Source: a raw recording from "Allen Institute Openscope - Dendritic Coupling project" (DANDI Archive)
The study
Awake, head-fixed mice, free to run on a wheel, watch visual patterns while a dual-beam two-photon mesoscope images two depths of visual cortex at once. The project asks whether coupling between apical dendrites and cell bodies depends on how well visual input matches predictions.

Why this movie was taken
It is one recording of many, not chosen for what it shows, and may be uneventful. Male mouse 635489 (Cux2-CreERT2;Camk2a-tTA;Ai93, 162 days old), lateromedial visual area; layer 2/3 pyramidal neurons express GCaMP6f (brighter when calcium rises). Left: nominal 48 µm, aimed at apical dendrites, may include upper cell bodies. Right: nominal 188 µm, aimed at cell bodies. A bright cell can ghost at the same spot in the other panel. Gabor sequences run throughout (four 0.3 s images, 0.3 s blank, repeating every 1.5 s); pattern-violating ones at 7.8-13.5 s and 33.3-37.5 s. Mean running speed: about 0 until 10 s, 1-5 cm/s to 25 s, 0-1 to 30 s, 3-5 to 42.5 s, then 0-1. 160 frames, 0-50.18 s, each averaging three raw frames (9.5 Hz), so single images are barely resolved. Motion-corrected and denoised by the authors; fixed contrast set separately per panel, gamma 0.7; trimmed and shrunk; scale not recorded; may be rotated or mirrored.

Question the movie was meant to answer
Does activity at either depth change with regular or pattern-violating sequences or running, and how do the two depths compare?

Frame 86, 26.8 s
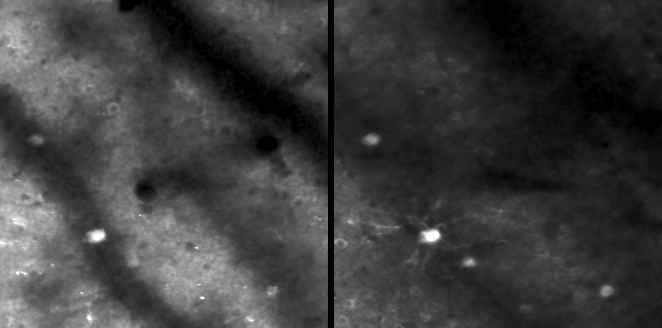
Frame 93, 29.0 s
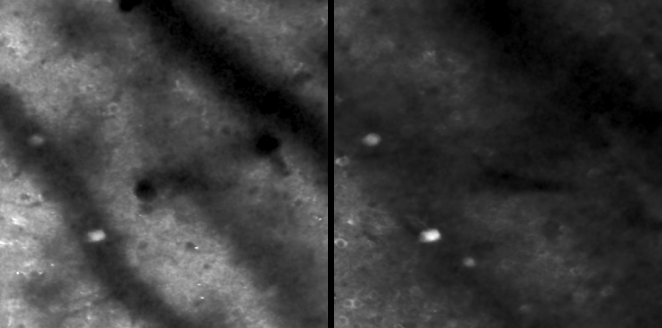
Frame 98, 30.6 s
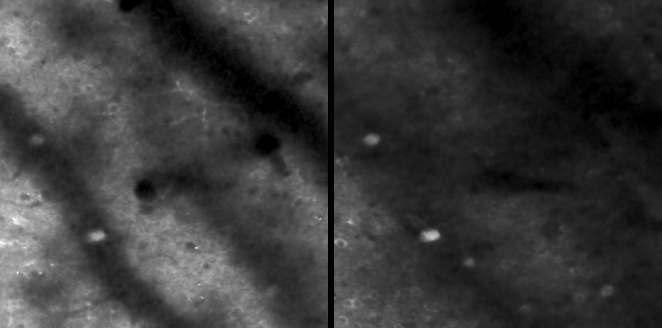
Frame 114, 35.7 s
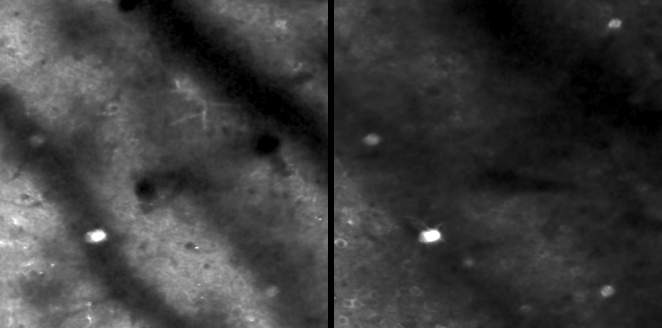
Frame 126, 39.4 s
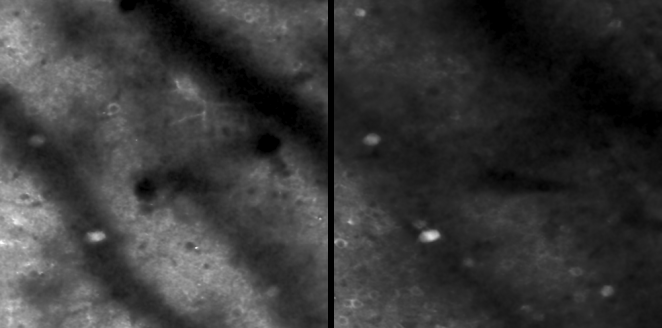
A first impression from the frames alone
Similar somatic bursts light very different amounts of the cell's dendrites. At 5.0 and 26.8 s the soma's flare comes with dendrites radiating widely. At 32.8 and 35.7 s the soma is again very bright, yet only short stumps or almost nothing show around it. The vertical superficial branch is also barely active near 33.1 s but flares near 35.3 s. Basal and candidate tuft invasion may therefore vary separately from the soma and from each other. Inference: spike frequency, compartment-specific inhibition or arousal could gate spread; the two weaker cases fall during faster running. The clipped soma hides its true amplitude, slow nuclear calcium stacks successive bursts, and dendrites clear within about a second, so sampling may miss peaks.

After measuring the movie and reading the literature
Similar cell-body flares light dendrites very unequally
In one mouse visual-cortex neuron, the dendrites around the cell body lit strongly in three fast, large flares and weakly in five slower or smaller ones. A small superficial dendrite that may belong to the same cell followed a different order.

Spikes and inhibition were not recorded and the superficial branch was not traced, so causes below are inferred; everything rests on one cell and eight events.

The first reader noticed that some flares of a nucleus-filled layer 2/3 soma come with a halo of dendrites and others, equally white, do not. The pixels confirm it. The white soma misleads because its core clips; its unclipped rim and its ghost in the other panel recover the order.

Three of eight events (5.0, 26.8, 41.3 s) light many basal dendrites, by 120-211 units; the other five give 4-34, against a quiet sd near 2. The three have the fastest somatic rises, 1082-1398 units per frame; the five have 283-830, several on top of calcium left over. A shared mask favours the strong bursts. Giving each event its own mask narrows the gap to 68-209 against 15-47, and makes 41.3 s no more efficient per somatic unit than 25.2 or 35.3 s. So dendritic signal does follow somatic rate (rho 0.71-0.88), but two- to seven-fold scatter leaves room for extra gain at 5.0 and 26.8 s, both during rest. The reader's refutation test is partly met: somatic increments at 33 and 35 s are indeed smaller, but one fixed curve is not shown. Near and far dendrites fade together. Running is not a strict gate, as 41.3 s spreads during running; a partial effect is open.

The superficial branch is two neighbouring spots. The upper brightens in two weaker events (25.2, 35.3 s) and hardly in the three largest. In two other sessions of this mouse it rises with this soma's single onset, beating all or 99.7% of control positions; in the main clip 0.9% of controls do as well. It is not deep-plane crosstalk. The lower spot also lights without this soma. Dissociation is therefore seen, ownership is not.

Processing: averaging three frames and denoising can soften and shift brief peaks, and sampling explains why 35.7 s looked emptier than 35.3 s. Clipping makes somata look equal; the maximum-contrast display hides this. None of these would create a several-fold dendritic difference, but a focus change could contribute, chiefly at 26.8 s. The excerpt is 480 of 37,408 raw frames, so typicality is unknown.

The record reports no result and no paper was found. The nearest opened work finds strength-dependent loss of dendritic signal, unaffected by locomotion, in layer 5 of awake mice; burst-frequency thresholds and branch-specific calcium entry are known in layer 2/3. The basal result is an ordinary new instance; the superficial spot merits one check in the unclipped recording.

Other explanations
1. Something besides spike rate (inhibition of the whole tree, local basal input, arousal other than running) adds gain at 5.0 and 26.8 s: about 15%. The two-fold scatter allows it; nothing here measures it.
2. Focus change: about 15%. Basal patterns differ between bursts (map correlation 0.62 for 5.0 against 26.8 s, 0.47 for 5.0 against 41.3 s), and own masks halve part of the contrast. It is less able to explain weak events whose proximal stumps stay in view.
3. Running gates spread: about 7%. Dendrites spread at 41.3 s in a running bin of about 4 cm/s and little at 25.2 s with about 0-1 cm/s. But the two bursts with most dendrite per soma, 5.0 and 26.8 s, are at 0-1 cm/s, which is the direction the reader proposed; eight events cannot exclude a partial effect.
4. Pattern violation: about 3%. One weak event (35.3 s) lies in a violating block; four other weak events do not.
5. For the superficial spot: branch-specific tuft activity of this cell (about 40%), another neuron's dendrite sharing its input (about 40%), axial movement or overlapping dendrites (about 20%).

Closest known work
Nearest opened: PMC6974354 (passages; Francioni 2019), awake mouse V1, layer 5. About 40% of somatic events attenuate towards the tuft depending on amplitude and distance; low-frequency back-propagation is blamed; locomotion does not alter coupling; about 3% of events are branch-specific. Same: event strength sets spread. Differs: layer 5, apical, distance-dependent. Left as new: only an instance in basal dendrites of one L2/3 cell in LM, and an unproven superficial spot that does not follow the basal order.
PMC3693071 (passages): rat prefrontal cortex; critical burst frequency for dendritic calcium electrogenesis, found in some L2/3 cells and higher than in L5. Electrophysiology only.
PMC8979587 (passages): L2/3 slices; some branches show little calcium entry to back-propagating spikes while sister branches respond. A branch property in slices, not event-to-event switching.
PMC5504123 (passages): basal dendrites of rat L5 in slices; calcium depends on spike pattern in thick-tufted cells.
PMC6740370 (Waters 2003, supralinear tuft calcium in L2/3 in vitro and in vivo): could not be opened, known only by title; closest lead.

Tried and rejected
Whole-branch ROI at x 88: mixed several structures and in other movies also fired with other deep cells, so it was split. Left-plane branches at x 0-85, y 208-325: bright at 5.0 s, with almost nothing at 26.8 and 41.3 s, so probably another cell. Distance-graded failure: not seen. Strict running gate: contradicted by 41.3 s. A shared mask alone: shown to exaggerate the contrast. The first motion check failed on a software argument and was rerun.

